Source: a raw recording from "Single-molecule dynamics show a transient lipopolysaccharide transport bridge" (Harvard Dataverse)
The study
The authors film single dye-labelled subunits of the machine (LptA, B, C, D or E) in bacteria, inferred to be live Escherichia coli. These proteins carry LPS from the inner to the outer membrane. The collection compares subunits and treatments, with controls, using fast movies for tracking and slower ones for spot lifetimes.

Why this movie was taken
It is one of several recordings after 90 min with an LPS-synthesis (LpxC) inhibitor at half the MIC (compound unknown), to be compared with untreated controls. Yellow to white is labelled LptB, the cytoplasmic ATPase of the inner-membrane complex (subunit inferred from strain number; tag and dye unknown). Blue is cell bodies from one phase-contrast still taken about 40 s earlier and repeated in every frame, so it cannot show change and may be offset. TIRF lights only the coverslip side. 150 frames, 0.10 s apart, 0 to 15.2 s of a 51 s recording; a 30.7 µm spot-rich crop, 0.080 µm per pixel, smoothed, background-subtracted, fixed contrast, no bleach or drift correction. No stimulus during filming. Spots may also vanish by bleaching, blinking or leaving the lit zone; some may be dye on the glass.

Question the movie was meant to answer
How do LptB molecules move when LPS synthesis is inhibited, and does this differ from untreated cells?

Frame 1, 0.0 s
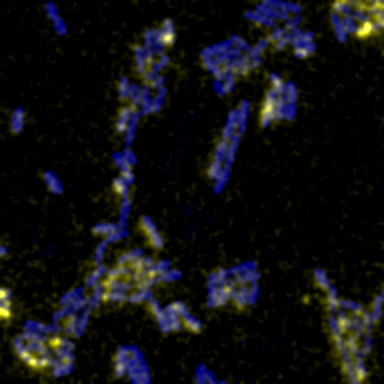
These bacteria, inferred to be *E. coli*, build LPS at the inner membrane and must move it across the periplasm to the cell surface. From other work, a pair of LptB ATPases on the cytoplasmic face powers LptF and LptG, which pull LPS out of the inner membrane and push it through LptC and a bridge of LptA to LptD/E in the outer membrane. An LptB locked into a complete bridge should be nearly immobile, because it is tethered to the slow outer membrane; LptB in an unbridged complex should wander in the inner membrane, and any free in the cytoplasm would be too fast to resolve at 0.1 s. LpxC inhibition cuts LPS supply at its first committed step, so the recording asks whether bridges persist when cargo is scarce.

At the start, LptB signal spreads as diffuse haze over many cells, with brighter patches in a few clusters and little in several isolated rods. The haze probably comes from many overlapping or moving molecules plus cell background, and the brightest patches probably hold several fluorophores. The cells remain rod-shaped, many in chains and packed groups, without obvious lysis. A spot on bare glass beside one group is probably stray dye. One frame cannot separate bound from mobile LptB.

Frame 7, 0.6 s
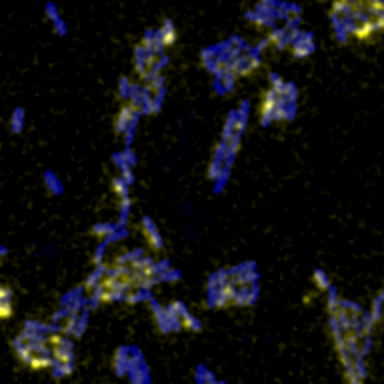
Two kinds of LptB behaviour begin to separate. The brightest LptB patches, at the end of the upper chain, midway along it and in the lower packed group, persist through every frame and stay within roughly 0.1-0.2 µm of where they began. A complex wandering in the inner membrane at about 0.05 µm²/s, a plausible value for a membrane protein, would typically move about 0.3 µm in this time, so these molecules are probably confined. Tethering through an LptA bridge would explain that, but so would clustering or stuck dye: the spot on bare glass holds its place just as well.

Between these patches, the LptB haze rearranges from frame to frame, probably through mobile complexes mixed with noise and blinking. A faint spot in the chain just below its midway patch is clear only in the last two frames, too briefly to tell arrival from blinking. Nothing yet shows a bridge forming or breaking.

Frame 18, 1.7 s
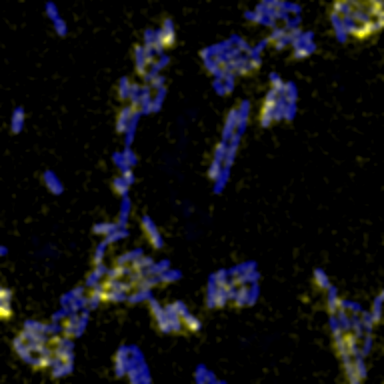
A new LptB signal appears at the edge of the central packed group. This site, facing the linking group, is at background until about 1.5 s and lit by 1.7 s, about 1 µm from an LptB spot already fixed at the edge. A wandering complex captured there would look like this, but so would a dye switching on, and no path leads in. One or two frames cannot show that it is held.

The older edge spot stays within about 0.1 µm, and another, about 1 µm inside the group, within about 0.2 µm. A complex wandering at the assumed 0.05 µm²/s would typically move nearly 0.5 µm over this 1.1 s, so confinement looks more likely than before. It fits LptB held by a bridge despite scarce LPS, though stuck molecules would look the same. The flicker of the older edge spot is no larger, in proportion, than that of the spot on bare glass, so it need not be blinking.

Other LptB signals are brief. In the small group linking the two lower packed groups, a spot emerges at about 1.3 s, peaks at 1.5 s and fades by 1.7 s, perhaps a pausing complex or a blinking dye. The midway chain patch dims at 1.7 s, and the faint spot below it is gone.

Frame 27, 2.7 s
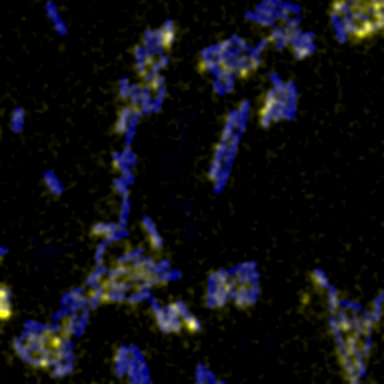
LptB at the newly lit edge site stays on. Though weaker than its neighbours, it is detected in the same place to 2.7 s, so its appearance was not a one-frame flicker. The older edge spot holds within about 0.1 µm and the inner spot, about 1 µm from it, within about 0.2 µm. The older spot's dips at 2.0 and 2.2 s last a single frame each, with full brightness between, and resemble the unsteadiness of the spot on bare glass. They are therefore evidence neither of blinking nor of a bridge breaking.

The lower-left group does lose LptB signal. Two of its bright sites, both present at the start, fade to background by about 2.3 and 2.6 s without a visible path away, which bleaching explains at least as well as release. Its inner spot, next to the linking group, keeps its place through 2.0-2.7 s and ends brighter; free wandering would typically carry it about 0.4 µm, so it also looks confined. The extra brightness could be dye recovery or a second LptB.

LptB signal in the linking group is bright again at 1.8 s and faint at 2.2-2.3 s, so its earlier fading was not clearly a departure. The midway chain patch is largely lost by 2.7 s, from bleaching, blinking or movement.

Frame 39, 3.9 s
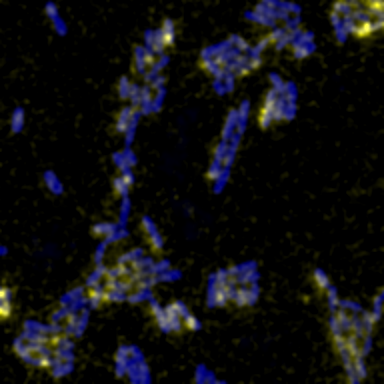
An LptB long held inside the central group's edge goes dark. The inner site, about 1 µm inside the older edge spot, is bright from 2.9 to 3.2 s, weak at 3.3-3.4 s and at background by 3.5 s. It had been lit in the same place, within about 0.2 µm, since the recording began, when free wandering at the assumed rate would typically give about 0.8 µm. This was therefore an apparently confined LptB rather than a passing complex, and its loss could be bleaching, blinking or release from a bridge. It did not jump to the two edge sites, which were lit alongside it and persist throughout, each within about 0.2 µm.

The lower-left inner LptB stays bright to about 3.2 s, dims at 3.3 s, is nearly lost at 3.5-3.6 s and faintly returns there by 3.9 s. This dark spell lasts several frames, so it is more than noise; blinking of a confined molecule, or loss of one of several dyes, explains it more simply than a bridge breaking and re-forming. The isolated rod's lower end also brightens briefly at 3.3 s, without a traceable path.

Some of these molecules probably remain in bridges despite scarce LPS, although clustering or sticking would look the same.

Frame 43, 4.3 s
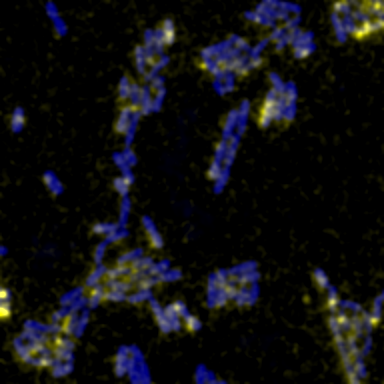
LptB at the older of the two central-edge sites loses its signal abruptly. It is at full brightness to 4.2 s, then falls to about a third at 4.3 s, after staying within about 0.1 µm since the start, when free wandering at the assumed rate would typically give about 0.9 µm. No path leads away. A fall this sharp fits one fluorophore bleaching or switching off; release from a bridge is possible but would have to carry the complex out of the spot within about one frame. The other edge site, about 1 µm away and nearer the linking group, stays lit in place, so the loss is not a change in focus or lighting.

In the linking group, LptB signal strengthens from about 4.0 s and by 4.3 s is brighter and elongated. Having flared here before, it may mark a recurrently blinking molecule rather than only passing complexes. A freely wandering complex would typically move only about 0.25 µm in 0.3 s, so this stay is too short to prove tethering. A spot on the right flank of the lower-right group also persists from 4.0 s.

The glass spot flares at 4.0 s and fades at 4.1 s, showing that one-frame changes need no Lpt activity.

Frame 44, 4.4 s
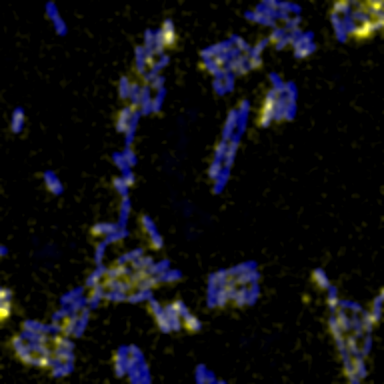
LptB at the older central-edge site is now gone: its signal has fallen to background, completing in about two frames the loss that began at 4.3 s. A drop from full brightness to nothing, without a dimmer plateau, suggests that a single fluorophore marked this site rather than a large cluster of labelled LptB. Bleaching is the simplest cause, and release followed by fast departure remains possible.

The site nearer the linking group, about 1 µm away, is dimmer in this frame but within its usual scatter, so nothing shows it switching off. The lost molecule did not move there, because both sites had been lit together.

LptB in the linking group keeps its place but is dimmer and less elongated, so the stretched shape was probably a brief overlap or noise. In the lower-left group, one spot holds its position and another, at the group's lower edge, looks sharper. LptB signal at the free pole of the chain's side cell also brightens, with no traceable path. One 0.1 s step cannot separate these changes from flicker, and none shows a bridge forming or breaking.

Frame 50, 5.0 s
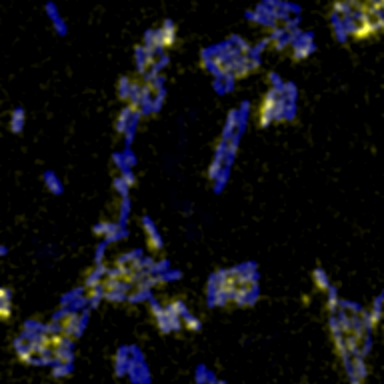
LptB at the lower edge of the lower-left group disappears in one step. It is fully bright to 4.9 s, weak at 5.0 s, and had kept its place within about 0.1 µm; since the start, free wandering at the assumed rate would typically give about 1 µm. As at the central edge, an abrupt loss from a steady level fits one fluorophore bleaching on a confined LptB, though release cannot be excluded. The central-edge site lost at 4.3-4.4 s has stayed dark, which favours bleaching or departure over a short blink.

The lower-left inner LptB, next to the linking group, weakens at 4.5-4.6 s, then brightens from 4.7 s to 5.0 s within about 0.2 µm. Dye recovery or a second LptB could explain the gain.

The LptB in the linking group has stayed within about 0.2 µm since it strengthened after 4.0 s, when a freely wandering complex would typically move about 0.45 µm, so it may be confined. At the central group's edge, the site nearer the linking group stays lit.

Signal at the side cell's pole fades by 4.6 s, while LptB at the isolated rod's lower end brightens at 4.9-5.0 s. Neither leaves a traceable path, so mobile LptB remains unproven.

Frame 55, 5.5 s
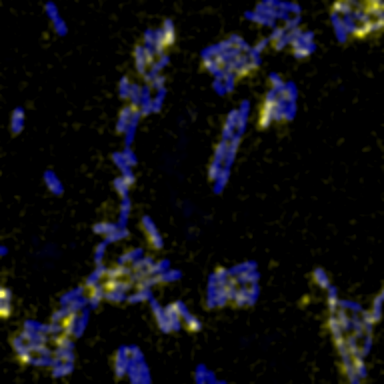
LptB returns to the central group's inner site. A spot flares at 5.5 s within about 0.3 µm of where the long-held inner LptB went dark at 3.3-3.5 s, about 1.5 µm from the edge site nearer the linking group. Signal returning to a used site fits a confined molecule whose dye recovered, but a new or mobile complex could produce one bright frame just as well. It is not the lost edge neighbour relighting, which lay about 1 µm away and stays dark.

The lower-left group's lower-edge LptB, lost at 5.0 s, also stays dark. Its inner LptB dips at 5.2 s, recovers at the same site by 5.4 s and then weakens; so short a dip may be blinking or noise and is weak evidence about any bridge.

The linking-group LptB dims at 5.2 s, then brightens to 5.5 s, staying within about 0.2 µm. Since about 4.0 s a freely wandering complex would typically have moved about 0.55 µm, so confinement gains some support. At the central group's edge, the site nearer the linking group persists. LptB signal at the isolated rod's lower end fades without a traceable path.

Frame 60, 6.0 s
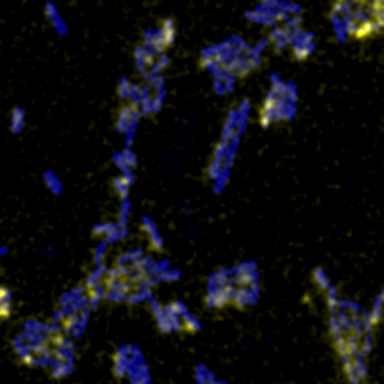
LptB at the inner spot of the central group, about 1.5 µm from the site nearer the linking group, proves more than a one-frame flare. It weakens at 5.6 s, is bright from 5.7 to 5.9 s, and is nearly lost at 6.0 s, all within about 0.2 µm. This makes a quick passage less likely than the previous note allowed. Even so, a freely wandering complex would typically move only about 0.3 µm in 0.4 s, so tethering is unproven, and its sudden loss could be blinking, bleaching or departure.

The linking-group LptB gives stronger evidence: after two seconds it is still within about 0.2 µm, where free wandering would typically give about 0.6 µm. It dims by 6.0 s without moving. LptB at the lower-left inner site brightens at 5.7-5.8 s and weakens again, also in place. Some LptB therefore stays confined under LpxC inhibition, perhaps in bridges, but clustering remains possible and no release is resolved.

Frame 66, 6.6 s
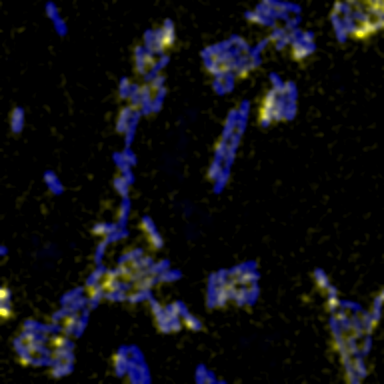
LptB at the central group's inner site now looks confined rather than departed. After staying dim to 6.2 s, it relights at 6.3 s about 1.5 µm from the site nearer the linking group, as before, and holds within about 0.2 µm to 6.6 s. This revises the open reading of its loss at 6.0 s: blinking is now likelier than departure, though a new complex arriving at a favoured site could look the same.

The linking-group LptB flares at 6.2-6.3 s and dims in place; after 2.6 s, free wandering at the assumed rate would typically give about 0.7 µm. The lower-left inner LptB is bright at 6.1 s, faint at 6.2 s, then bright again from 6.3 s. Both are bright together at 6.3 s, so one molecule hopping between them is unlikely.

Several LptB sites thus persist under LpxC inhibition. Bridges could hold them, but clustering could too, and without untreated cells no drug effect can be judged.

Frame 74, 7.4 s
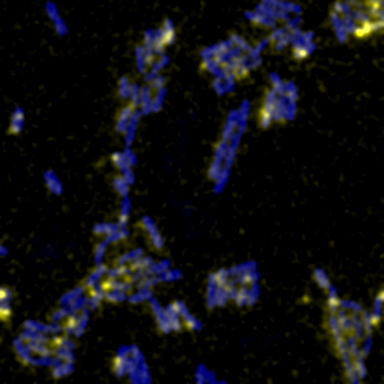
LptB in the linking group begins to move. After holding within about 0.1 µm from 5.4 to 6.3 s, it shifts steadily by about 0.3 µm toward the central group by 7.4 s, bright throughout. A freely wandering complex would typically move about 0.45 µm in one second, so this stretch fits a slowly diffusing inner-membrane complex and weakens the earlier case for a bridge. Two nearby LptB molecules changing brightness in turn could mimic the shift.

The central group's inner LptB stays in place through a brief dip at 7.1 s, while the edge site nearer the linking group and the lower-left inner site also hold their positions. All can be seen together, so they are separate populations. Bridges surviving on scarce LPS would explain the fixed ones; clustering or sticking still could too.

A new LptB spot switches on at the flank of the thin upper chain at 6.9-7.0 s and is still lit at 7.4 s, too briefly so far to show tethering. Signal at the side cell's pole flares at 7.2-7.3 s and fades as a spot about 2 µm away, near the chain's junction, brightens; the latter had been rising since 6.8 s, so this need not be movement. No release is resolved.

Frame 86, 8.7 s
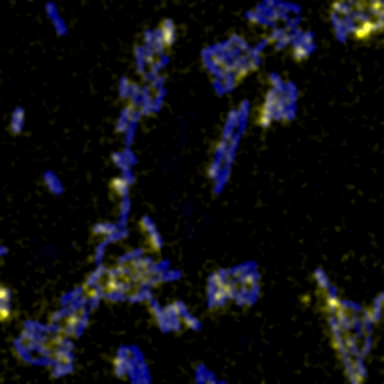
LptB in the linking group keeps moving and becomes the clearest travelling signal. By 8.7 s it lies about 0.5 µm from where it sat until 6.3 s, closer to the central group, and it never goes dark on the way. If one molecule, this slow shift corresponds to roughly 0.03 µm²/s, near the assumed free rate, so a slowly wandering, unbridged complex is plausible; two LptB molecules lit in turn remain an alternative. By contrast, the site at the central group's edge stays within about 0.1-0.2 µm. The lower-left inner LptB, bright at 8.3 s, is nearly lost at 8.7 s; its earlier recoveries make blinking as likely as release.

The central group's inner LptB dims at 7.5-8.0 s, returns at its old place by 8.3 s, then lies about 0.3 µm further into the group by 8.7 s. A moving complex or a second LptB could explain this.

In the isolated rod, LptB signal favours the upper end at 7.7-7.9 s, then the lower flank about 2 µm away from 8.1 s. One molecule would need roughly 2 µm²/s, so separate molecules are likelier. LptB lower in the thin chain strengthens from 8.3 to 8.7 s, alongside the spot above it, which stays within 0.1 µm.

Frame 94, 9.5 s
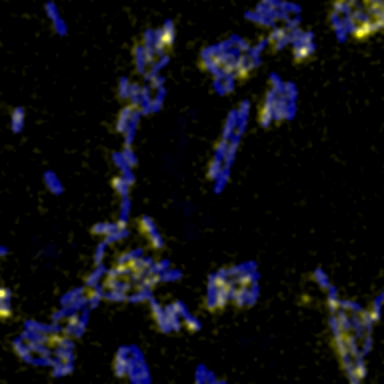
LptB on the flank of the thin upper chain switches off as sharply as it came on. Lit from 6.9-7.0 s, it weakens at 8.7 s and is at background by 8.8-8.9 s, having stayed within 0.1 µm for 1.8 s, when free wandering at the assumed rate would typically give about 0.6 µm. Single steps on and off fit one labelled LptB, held in place while lit. A complex captured and later released would look like this, but so would one dye blinking on and bleaching.

LptB at the central group's inner site drifts back toward its old place and holds within about 0.3 µm, is brightest at 9.1-9.2 s, then vanishes by 9.4 s. Its abrupt loss fits a dye switching off better than gradual wandering, though release remains possible. Another LptB signal, roughly 2 µm deeper, strengthens at 9.2 s while the inner site is still lit, so it is not that molecule relocated.

The linking-group LptB now pauses, within about 0.1 µm, about 0.5 µm from where it sat until 6.3 s. The lower-left inner LptB returns only weakly by 9.4 s, near its old position, and a spot recurs at the chain junction from 9.1 s. Confinement persists under inhibition, with bridging and clustering unresolved.

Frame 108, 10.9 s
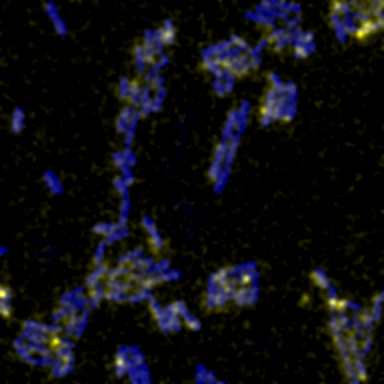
LptB in the lower-left group's inner site recovers from its weak spell and becomes the clearest signal in that group. It climbs from 9.9 s to a peak near 10.4 s and stays bright to 10.9 s, within about 0.2 µm, when free wandering from 9.5 s would typically give about 0.5 µm. Its centre lies about 0.15 µm from that of the LptB lit here from 4.3 to 8.6 s, so this may be a second LptB beside the first as easily as one recovering dye.

The linking-group LptB fades after 9.7 s and is not distinct by 10.4-10.9 s, ending its slow shift. It leaves no visible path, so bleaching or blinking is as plausible as departure. In the central group, LptB lights for about two frames at 10.1-10.2 s, roughly 0.4 µm from where the inner spot vanished at 9.4 s; this could be a different or moving molecule, so it does not decide between blinking and departure. The edge site stays lit in place, while the deeper signal fades into haze from 10.0 s.

At the chain junction, LptB is bright from 10.3 to 10.7 s and gone by 11 s. In the isolated rod, LptB favours the upper end to 9.7 s and the lower end by 10.4 s; separate molecules remain plausible.

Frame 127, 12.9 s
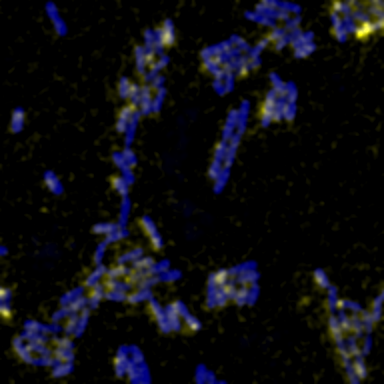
LptB at the lower-left inner site remains confined, then loses its signal without visible movement. It stays within about 0.2 µm through 12.2 s, so since 9.5 s it has held where free wandering at the assumed rate would typically give about 0.7 µm. It is bright to 12.3 s, flickers at 12.4-12.8 s and is lost by 12.9 s. Bleaching or blinking, possibly of more than one dye, explains this as well as bridge release does; earlier recoveries here mean the loss may be temporary.

LptB at the central group's edge stays lit and in place, now for 11 s since it appeared at 1.7 s, when free wandering would typically give about 1.5 µm. Its flicker is no greater, in proportion, than that of glass-bound dye, so this is strong evidence of immobility but does not by itself identify a bridge.

In the square packed group beyond, LptB sites about 2 µm apart are lit together at 11.8 s. One of them is still bright at 12.3 s and falls to background by 12.6 s, while the other stays lit, so the shift toward one side is a loss rather than travel. Confinement persists under LpxC inhibition, but bridges and clustering remain indistinguishable.

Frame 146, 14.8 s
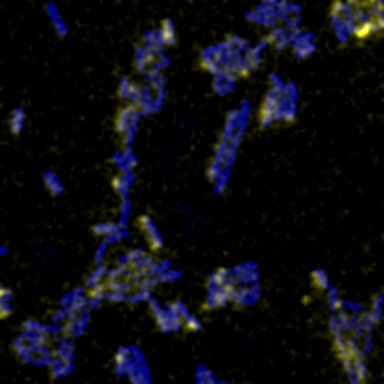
LptB at the central group's edge remains the steadiest confined signal: it stays lit from 12.9 to 14.8 s within about 0.1-0.2 µm, where free wandering at the assumed rate would typically give about 0.6 µm. About 3 µm deeper, another LptB signal is faint at 12.9-13.5 s, peaks at 13.8-13.9 s, weakens from 14.2 s and is indistinct by 14.8 s, all in one place. This rise and fall in place fits blinking, brief overlap, or a second LptB joining and leaving, more than a complex passing through.

LptB also relights midway along the thin chain from about 13.5 s and stays bright to 14.8 s. In the isolated rod, the upper end flares at 13.3-13.4 s, and LptB lights both ends, about 2.4 µm apart, together at 14.8 s, supporting separate molecules over one crossing the cell. The lower-left inner LptB stays dark for nearly 2 s, longer than its earlier weak spell of about a second, so bleaching, departure or release is now likelier than a short blink.

Confinement therefore persists under LpxC inhibition, perhaps through surviving bridges; only untreated controls can show whether its extent has changed.

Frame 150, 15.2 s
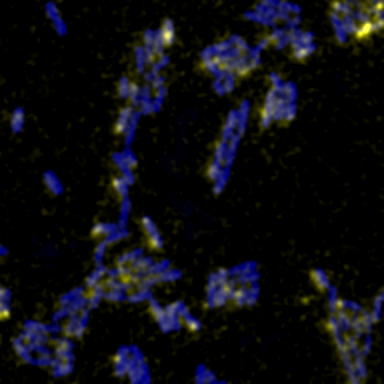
LptB about 3 µm inside the central group's edge lights up again, at close to the site where it faded before 14.8 s. It is distinct by 15.0 s and stays within about 0.2 µm to 15.2 s. Free wandering would typically give only about 0.25 µm in 0.3 s, so the stay itself proves little. The return to a used site favours blinking of a confined LptB, although a new complex arriving there could look the same.

The edge LptB remains lit alongside it in place, so neither has replaced the other. The side cell's pole brightens at 15.1-15.2 s, as it has before, again without a traceable path. The lower-left inner site shows no clear recovery.

This stretch ends with several LptB populations apparently confined under LpxC inhibition, perhaps in surviving bridges, perhaps in clusters. No bridge release is resolved, and mobile LptB rests mainly on the linking group's slow shift of about 0.5 µm between 6.3 and 8.7 s; any drug effect needs the untreated controls.

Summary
LptB powers the inner-membrane complex that extracts LPS and, in other work, pushes it along an LptA bridge to the outer membrane. A bridged LptB should barely move; an unbridged one should wander. Here, 90 min into LpxC inhibition, the cells show fixed LptB sites, at least one slowly shifting signal, and haze.

The central group's edge site (nearer the linking group) lights at about 1.7 s and then stays put to 15.2 s, almost as still as dye on bare glass. Its neighbour, and a site at the lower-left group's lower edge, are equally still until they vanish in single steps at 4.3-4.4 s and 5.0 s and do not return. A spot on the thin chain switches on at 6.9-7.0 s and off at 8.7-8.8 s without moving. Such steps fit one labelled LptB each, more than large clusters; bleaching or blinking is the simplest cause of loss, but release is possible. The linking-group LptB instead shifts about 0.5 µm between 6.3 and 8.7 s, then fades after 9.7 s. The lower-left inner LptB peaks near 10.4 s and is dark by 12.9 s. Total LptB signal in cells falls by about a fifth, as bleaching would cause. No bridge forming or breaking is resolved.

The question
The movie answers this partly. Under LpxC inhibition, much of the trackable bright LptB is confined: of 28 bright spots followed for 3 s or more, 22 ended within 0.2 µm of their start and six moved 0.3-0.5 µm. Free wandering at an assumed 0.05 µm²/s, the low end for *E. coli* membrane proteins (PMC4276291), would typically give almost 0.8 µm. Faster LptB would not have been followed, so these numbers are not the mobile share. Surviving bridges could explain confinement, but so could stuck dye, or membrane domains such as those that confine TonB (PMC5147803). Bridges need not survive: a full-MIC LpxC inhibitor lowers LptA and LptD levels (PMC8727689).

Whether movement differs from untreated cells is not answered. Another treated recording shows a similar mix, but two untreated recordings have too few bright, lasting spots in cells to compare, and in one of them several of the lasting spots lie on bare glass. That needs tracks from many treated and untreated cells, with bleaching measured.

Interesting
1. LptB signal recurs at cell ends: the upper chain's terminal cell (0.0-15.2 s), the side cell's pole (15.2 s) and both ends of the isolated rod (9.5 and 15.2 s). This could mean polar retention or aggregates, but cell tilt in TIRF could mimic it. Confidence is low to moderate. Test: map LptB against a uniform membrane marker, with and without inhibitor.

2. LptB signal differs strongly between cells: the corner cluster stays bright while some isolated rods stay dim. Expression, labelling or contact with the coverslip could differ. Confidence is high in the signal difference, low in its cause. Test: quantify LptB per cell in epifluorescence alongside a second, constitutive marker.

3. LptB signal returns to used sites, as at the central inner site (dark from about 3.5 s, back at 5.5 s; lost at 6.0 s, back at 6.3 s, within about 0.3 µm). Blinking is likeliest, but complexes might rebind at favoured places, such as persistent outer-membrane LptD/E. Confidence in rebinding is low. Test: compare dark times in fixed cells, and image LptD and LptB together.

